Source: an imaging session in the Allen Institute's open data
# A change the mouse ignores and its visual interneurons do not

A mouse was earning water by licking whenever one photograph gave way to another. For seven of the eight photographs it did so on 66% of changes. When the new picture was the eighth, image 77 of the set, it licked once in 29 chances and otherwise ran on without slowing. Yet the inhibitory neurons of its primary visual cortex answered those ignored changes as strongly as the ones that earned a reward.

This blind spot separates two things that normally arrive together: the cortex registering a change, and the animal braking, licking and drinking. The first roughly doubles the interneurons' response to a picture. The second pushes most of them below their usual level for seconds. The same hour also reveals three contrasting kinds of inhibitory cell: deep cells that follow the pictures, scattered cells that rise before each picture, and shallow cells that grow more active once the mouse has properly come to rest.

## The circuit and the experiment

Cortical interneurons release GABA and fall into a few families. From other work, parvalbumin (PV) cells pool nearby excitation and return fast inhibition to cell bodies. Somatostatin (SST) cells inhibit dendrites. VIP cells mainly inhibit other interneurons, and so can release excitatory cells from inhibition. Neurogliaform cells, common near the surface, spread slow inhibition. Here all the families carried the same calcium indicator, jGCaMP8s, so any family name given to a cell below is a guess.

The mouse, a 16-week-old female head-fixed on a running disc, was still in training on natural images. Eight planes between 30 and 290 µm deep, spanning roughly layers 1 to 3, were imaged almost 11 times a second. The account rests on 311 cell bodies, leaving out unreliable ones and those seen twice. Activity is given as a percentage of each cell's own average fluorescence, and a response is the rise 0.1 to 0.3 s after a picture appears. The four upper planes, down to 150 µm, were much dimmer than the rest, so a fixed background signal shrinks their percentages.

Each picture was shown for 0.25 s, followed by 0.5 s of grey, and repeated until it changed. For 51 minutes the mouse worked. It reported 131 of 226 changes, with a median delay of 0.55 s, and licked at about 7% of repeats. It ran for 89% of that time, typically at 29 cm/s, so running is this circuit's baseline condition. Then it quit the task, and two minutes later it began to rest.

## Interneurons signal a change whether or not the mouse acts

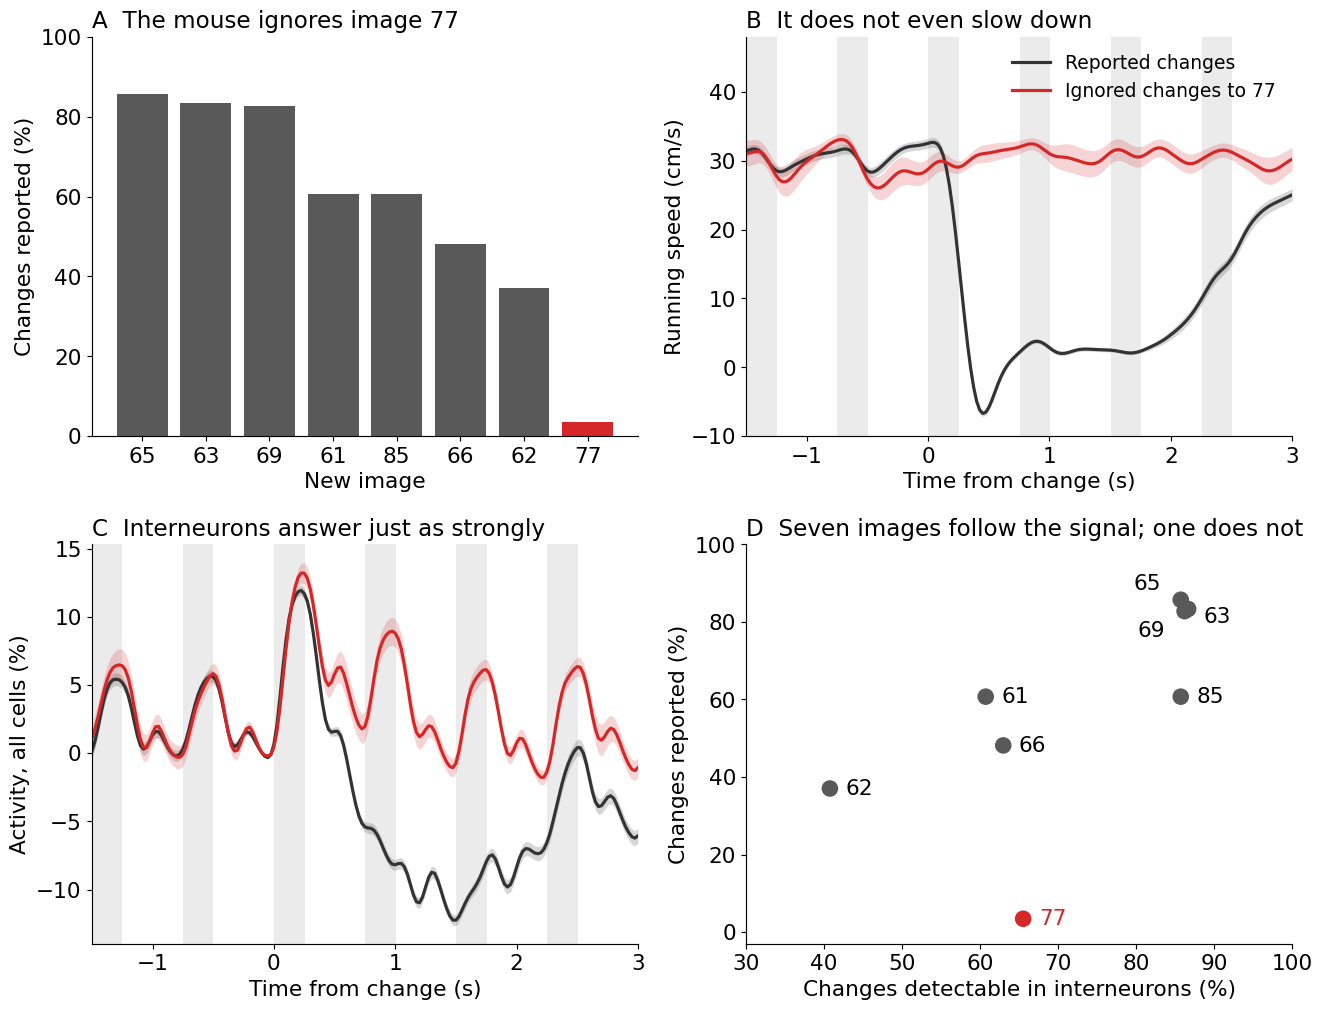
Across all cells, a repeated picture raised activity by 5.2% and a new one by 10.2%. The boost was widespread: 278 cells responded significantly more to a change, and none significantly less. Glow from the surrounding mesh of inhibitory fibres leaks into each cell's signal, but three cells in five kept the boost with that glow fully removed.

Image 77 was not a weak stimulus. Its repeats evoked 6.3%, as much as any picture. The 28 ignored changes to it evoked 11.6%, against 10.8% for rewarded changes to other pictures (panel C; grey bars mark the pictures). Measured against repeats of the same picture, the boost was 5.4 percentage points when ignored and 5.7 when rewarded, each uncertain by about a point. The pattern across cells identified the new picture correctly on 27 of the 28 occasions.

The mouse, meanwhile, made no move to answer (panel B). On ordinary misses it still slowed by about 12 cm/s, as though half persuaded. For image 77 it did not slow at all. It even dropped the slight check in its stride, about 3.5 cm/s on average, that followed repeats of the other pictures, so its running did tell image 77 apart. The failure ran in one direction only, since it reported 25 of 30 changes away from that picture.

The reverse case also occurred. On 178 occasions the mouse licked at a picture that had not changed, and the boost was zero, to within half a point. The boost therefore needs a new picture, and needs neither a lick nor a reward. It was still 5.6 points for 16 changes shown while the mouse ran on after quitting.

The probable mechanism is adaptation. Synapses carrying the repeated picture weaken, a new picture arrives through rested ones, and interneurons that pool many inputs inherit the difference. A model built on such synaptic depression reproduces adapting responses in this task, and part of the one-way pattern of errors that mice make (Hu and colleagues, 2021).

## For the other seven pictures, the signal does predict the lick

The change signal is not unrelated to behaviour. Among the other seven pictures, the boost was 5.7 points on hits and 3.5 on misses. A gap of 1.7 points remained after allowing for the picture, running speed and time in the session.

A change can be called detectable when the cells' joint pattern looks more like a change than 95% of repeats do, by a rule learned from the other pictures. The mouse reported 75% of detectable changes and 42% of the rest. Pictures whose changes were more often detectable were more often reported, with a correlation of 0.88 across the seven (panel D), though other rules gave as little as 0.6. Braking may contribute to this link, because it begins within about 0.15 s. With only that first 0.15 s of activity, the correlation fell to 0.64 and was no longer significant.

Image 77 falls far off the trend. Its changes were detectable 19 times in 29. That is less often than for rewarded changes, so its pattern was not entirely typical, but it is on a par with two pictures the mouse reported 48% and 61% of the time. Of those 19 detectable changes, the mouse reported one.

The information was thus present in this patch of cortex and did not lead to a lick. One guess is that the mouse had learned a shortcut, such as licking when some visual feature increases, and that image 77 lies at the bottom of that scale. This would explain why leaving the picture was easy and arriving at it was not. It also fits the running: the more a picture checked the mouse's stride when merely repeated, the more often changes to it were reported, with a correlation of 0.80 across the eight. Alternatively, the excitatory cells that carry the message onward, which were not recorded, may have responded poorly to it.

## Repeated pictures drive deep cells hardest

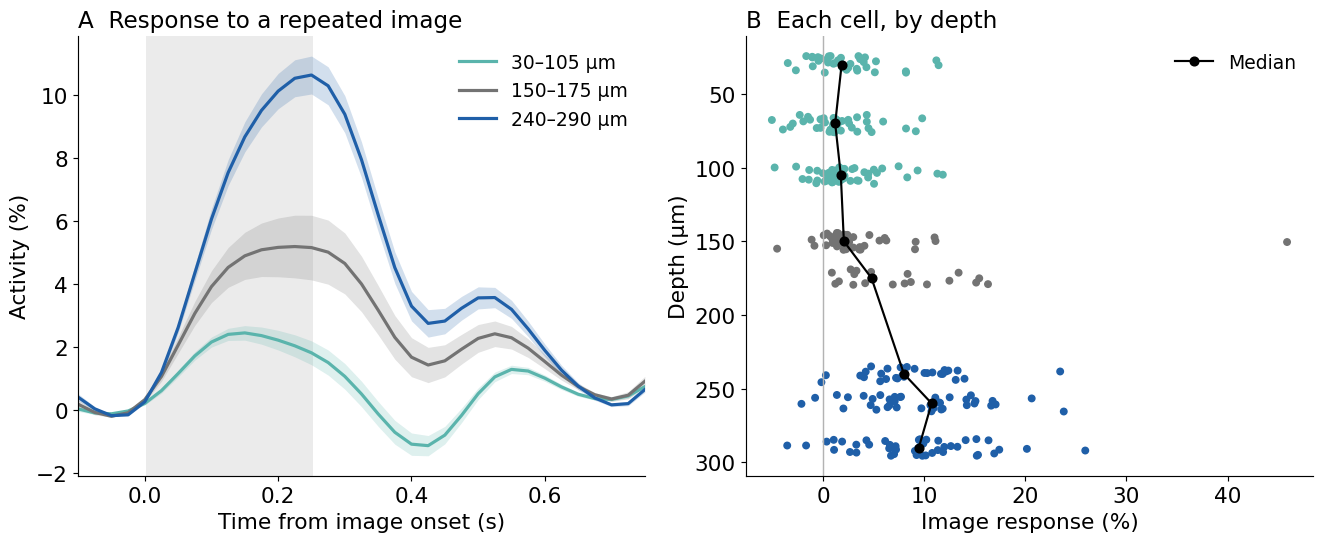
Repeated pictures excited 254 cells and suppressed 29, and 23 of the suppressed cells were shallow. The median response was 1.5% at 30 to 105 µm, 2.9% at 150 to 175 µm and 9.5% at 240 to 290 µm. The dimness of the upper planes exaggerates this gap. Allowing for it, deep cells responded about four times as strongly as shallow ones. The gradient also held within the bright planes, where responses doubled between 175 µm and the deeper levels.

The surrounding fibres responded strongly at every depth. Removing their glow in full still left deep cells at 5.5%, but brought the shallow median to about zero. The small shallow responses are therefore uncertain, while the contrast between depths is secure. The boost from a change depended far less on depth, at a median of about 4 points in shallow cells and 5 in deep ones. Shallow cells thus barely answer a repeated picture but clearly answer a new one.

Together the cells identified the picture on 90% of single showings, where chance is 12.5%. A hundred deep cells scored 80% and a hundred shallow cells 45%, but the deep cells were recorded more cleanly, and their advantage shrank or vanished when the noise was made equal.

The likely cause of the gradient is anatomy. From other work, deep cells lie nearer the input from layer 4 and the thalamus, and include more PV and SST cells. Near the surface, neurogliaform and VIP cells are commoner and receive much long-range and modulatory input.

All depths shared a second beat. Activity dipped about 0.17 s after the picture vanished and rebounded roughly 0.1 s later, significantly so in 183 cells. This could be a delayed response to the picture's disappearance, or the local network recovering from its own inhibition.

## Most preferences are broad and lasting, and a few build slowly

Four cells in five (251) distinguished among the pictures, but mostly by degree. Among cells responding by more than 5%, the typical one gave over half its best response to six of the eight.

These mild preferences held. A selective cell's profile across the pictures correlated at a median of 0.82 between the first and second halves of the working period. Randomly chosen halves gave 0.84, so time added almost nothing to ordinary variability. No selective cell reversed its profile. The single favourite stayed the same in only 49% of cells, but random halves gave 53%, so the swaps mostly reflect near ties. Stability was 0.79 even after setting aside the preferences that all cells shared. This is what one would expect if each interneuron sums a fixed, slightly biased sample of its excitatory neighbours.

About 6% of cells, most of them within 150 µm of the surface, had a sharper and slower kind of preference. While one particular picture was repeating they sat a median of 25% above their average, through the grey intervals as well, and at least twice as high as for any other picture. Two cells at 150 µm averaged 52% for image 62 and 42% for image 69. The preference was typically absent at the first showing and built up over about eight repeats, or six seconds. Running speed did not explain it, and the surrounding fibres typically moved by only 2%. A guess is that these cells draw on a narrow set of excitatory partners through synapses that strengthen with use, although calcium accumulating in the cell could add to the slow rise.

## One cell in ten rises before the picture

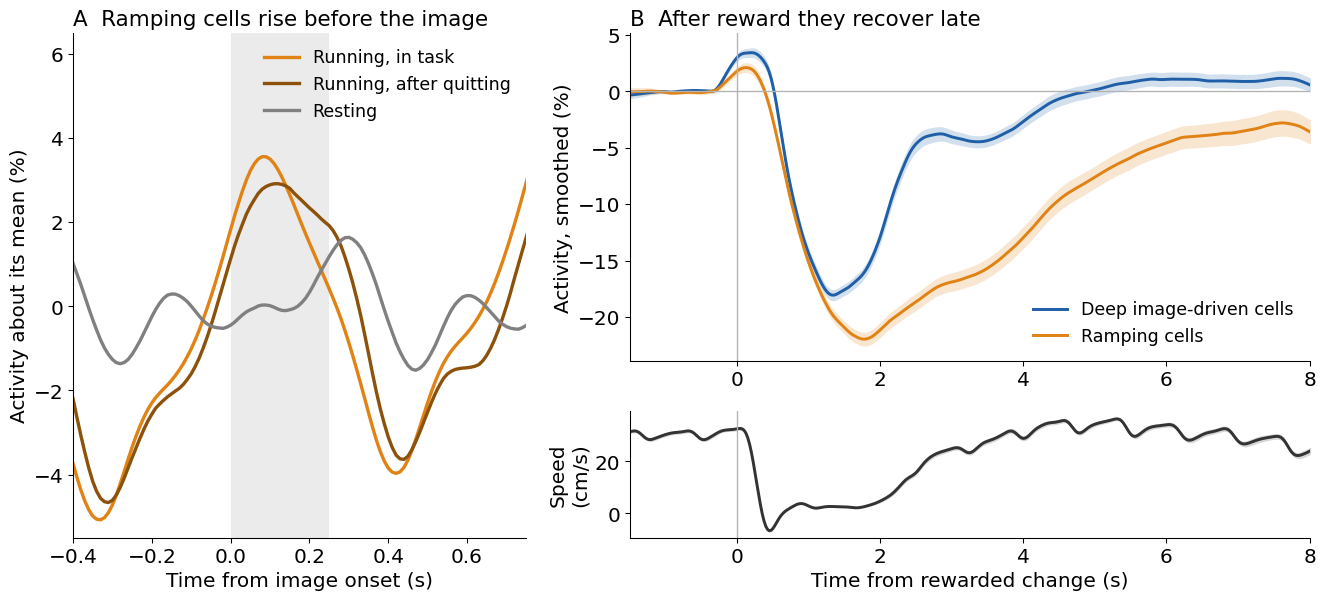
Thirty cells, spread over all eight planes, were already climbing while the screen was still grey. They gained 2.0% in about the last tenth of a second before each picture, when most cells and the surrounding fibres were fading. They peaked about 0.1 s after the picture appeared and then fell (panel A).

The ramp depended on the animal's state more than on the task. It was the same whether the mouse was speeding up or slowing down, and it persisted at 1.6% when the mouse had quit but was still running. At rest it was gone, and the cells faded by 1.3% along with their surroundings. All 30 cells were more active during running, by a median of 48%.

Their overall level also foreshadowed success. In the 1.5 s before a change they were about 4 points more active when a hit followed than when a miss did, and about 3 points after allowing for speed, picture and recent reward. The hit rate rose from 53% to 77% between their lowest and highest thirds of activity. Deep image-driven cells showed no such difference. This is modest evidence, and running speed itself was the better predictor. Nor does it explain the blind spot, because ten of the changes to image 77 arrived with these cells in their highest third.

VIP cells are known to ramp between familiar pictures in this task (Garrett and colleagues, 2020), which makes them the natural guess. The ramp need not be a prediction. A cell that is steadily excited during running and inhibited by each picture would recover along much the same course. No pictures were omitted in this session, so the two accounts remain open.

## Collecting a reward turns most interneurons down

After a hit the mouse stopped for about two seconds to drink. During that pause 270 cells fell significantly and only 14 rose, and the population dropped by 11%. Nothing of the sort followed the ignored changes to image 77, so the drop belongs to the action and its outcome.

Much of it is probably the loss of running. Cells that gained most from running elsewhere in the session fell furthest here, with a correlation of 0.68. Unrewarded stops to lick, which lasted less than half as long, produced a brief drop of 4%.

Recovery separated the cells (panel B of the figure above). Deep image-driven cells fell by 16% and came back with the running. At four to five seconds after the change, with the mouse back at full speed, they were within about 1% of their starting level. Ramping cells fell by 19% and were still 10% down at that time, even on trials where licking had ended. About half of that deficit reflects their raised level before hits. A sluggish indicator is an unlikely explanation, since the same cells follow every picture.

This goes against a simple expectation. In mice learning an auditory task, reward activates most VIP cells across the cortex (Szadai and colleagues, 2022). If the ramping cells here are VIP cells, any such signal was outweighed. A guess is that they track readiness for the next change, which lapses after a reward and takes seconds to rebuild.

## Rest slows the deep cells and recruits a shallow minority

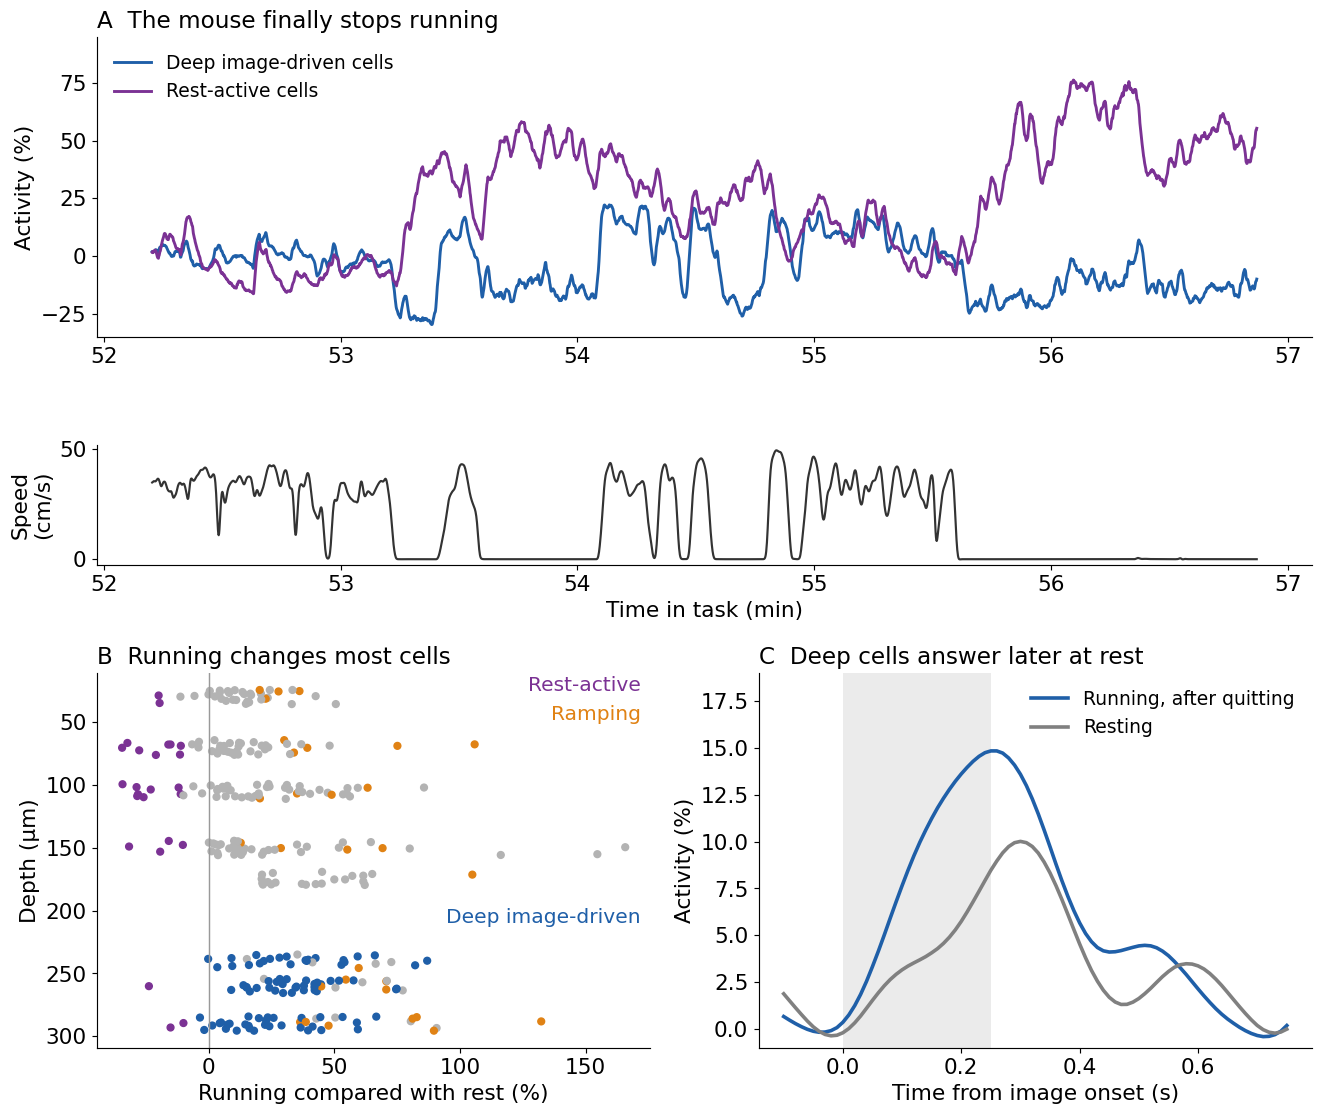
Near the end, the mouse alternated between running and real rest while the pictures continued. In two separate stretches, 238 cells (77%) were more than 5% more active during running. The median gain over all cells was 22%. It was 36% in the deep planes and 13% in the shallow ones, or about 20% once their dimness is allowed for. Each cell's gain was characteristic of it, correlating at 0.90 between the stretches.

Rest changed the timing of vision as well as its strength (panel C). Deep image-driven cells reached half their peak about 95 ms after picture onset during running, and about 180 ms at rest. This was mainly because the early part of the response weakened. The peak came only about 50 ms later, and shrank from 15% to 10%. The patterns that identified pictures during the task still worked on 88% of showings when the mouse ran after quitting, but on only 44% at rest. Loss of interest in the task therefore cost little, and the descent into rest cost a great deal. The eyes were not examined, so drooping lids or a shifted gaze could contribute.

Twenty-five cells went the other way, and were a median of 25% more active at rest. Twenty-two lay within 150 µm of the surface, and most barely responded to pictures. Slow fluctuations alone could yield that many such cells, but they behaved as a real group. Of 30 picked out in the first stretch, 27 kept their sign in the second. During the task, long before any rest, the group fluctuated together twice as strongly as other cells at the same depths, with correlations of 0.47 against 0.23.

These cells were slow (panel A). After each of four long stops, deep cells dropped within about two seconds. The rest-active cells took two to five seconds to start climbing, and were up by 16 to 41% after about ten. After the final stop they reached 54% at 12 to 20 seconds. The two-second drinking pauses left them unchanged on average, and one short run failed to switch them off. A guess is that they follow a slow decline in arousal more than the movement of the legs.

Other work shows that certain interneuron subtypes, including some neurogliaform cells, fire most in quiet, synchronised states, and that such subtypes express more inhibitory receptors for acetylcholine (Bugeon and colleagues, 2022). Gradual release from acetylcholine is a plausible mechanism here, though it was not measured.

## Two unusual cells

One cell at 150 µm responded to repeated pictures by 46%, more than twenty times the median of its plane and well beyond any deep cell. Its preferences were almost perfectly stable, correlating at 0.98 between halves.

Another, at 290 µm, rose by 22% during drinking, going up on 89% of rewards, although running affected it little. The size is uncertain, because its raw brightness merely held steady while its surroundings dimmed by 16%. It may be released when the interneurons that normally inhibit it fall quiet.

## What this session adds

In this one mouse, inhibition in the upper visual cortex carried a fast visual signal and a slower behavioural one. The visual signal was strongest in deep cells, stable through the working period, and on average doubled by a change even when the animal did not respond. The behavioural signal ran on different clocks in different cells: a second or two in the deep cells, several seconds in the ramping cells, and five to ten or more in the rest-active ones. These are correlations from a single hour, and the rest findings come from its last seven minutes. They do show that a learning animal can consistently fail to report a change that its own visual cortex has registered.

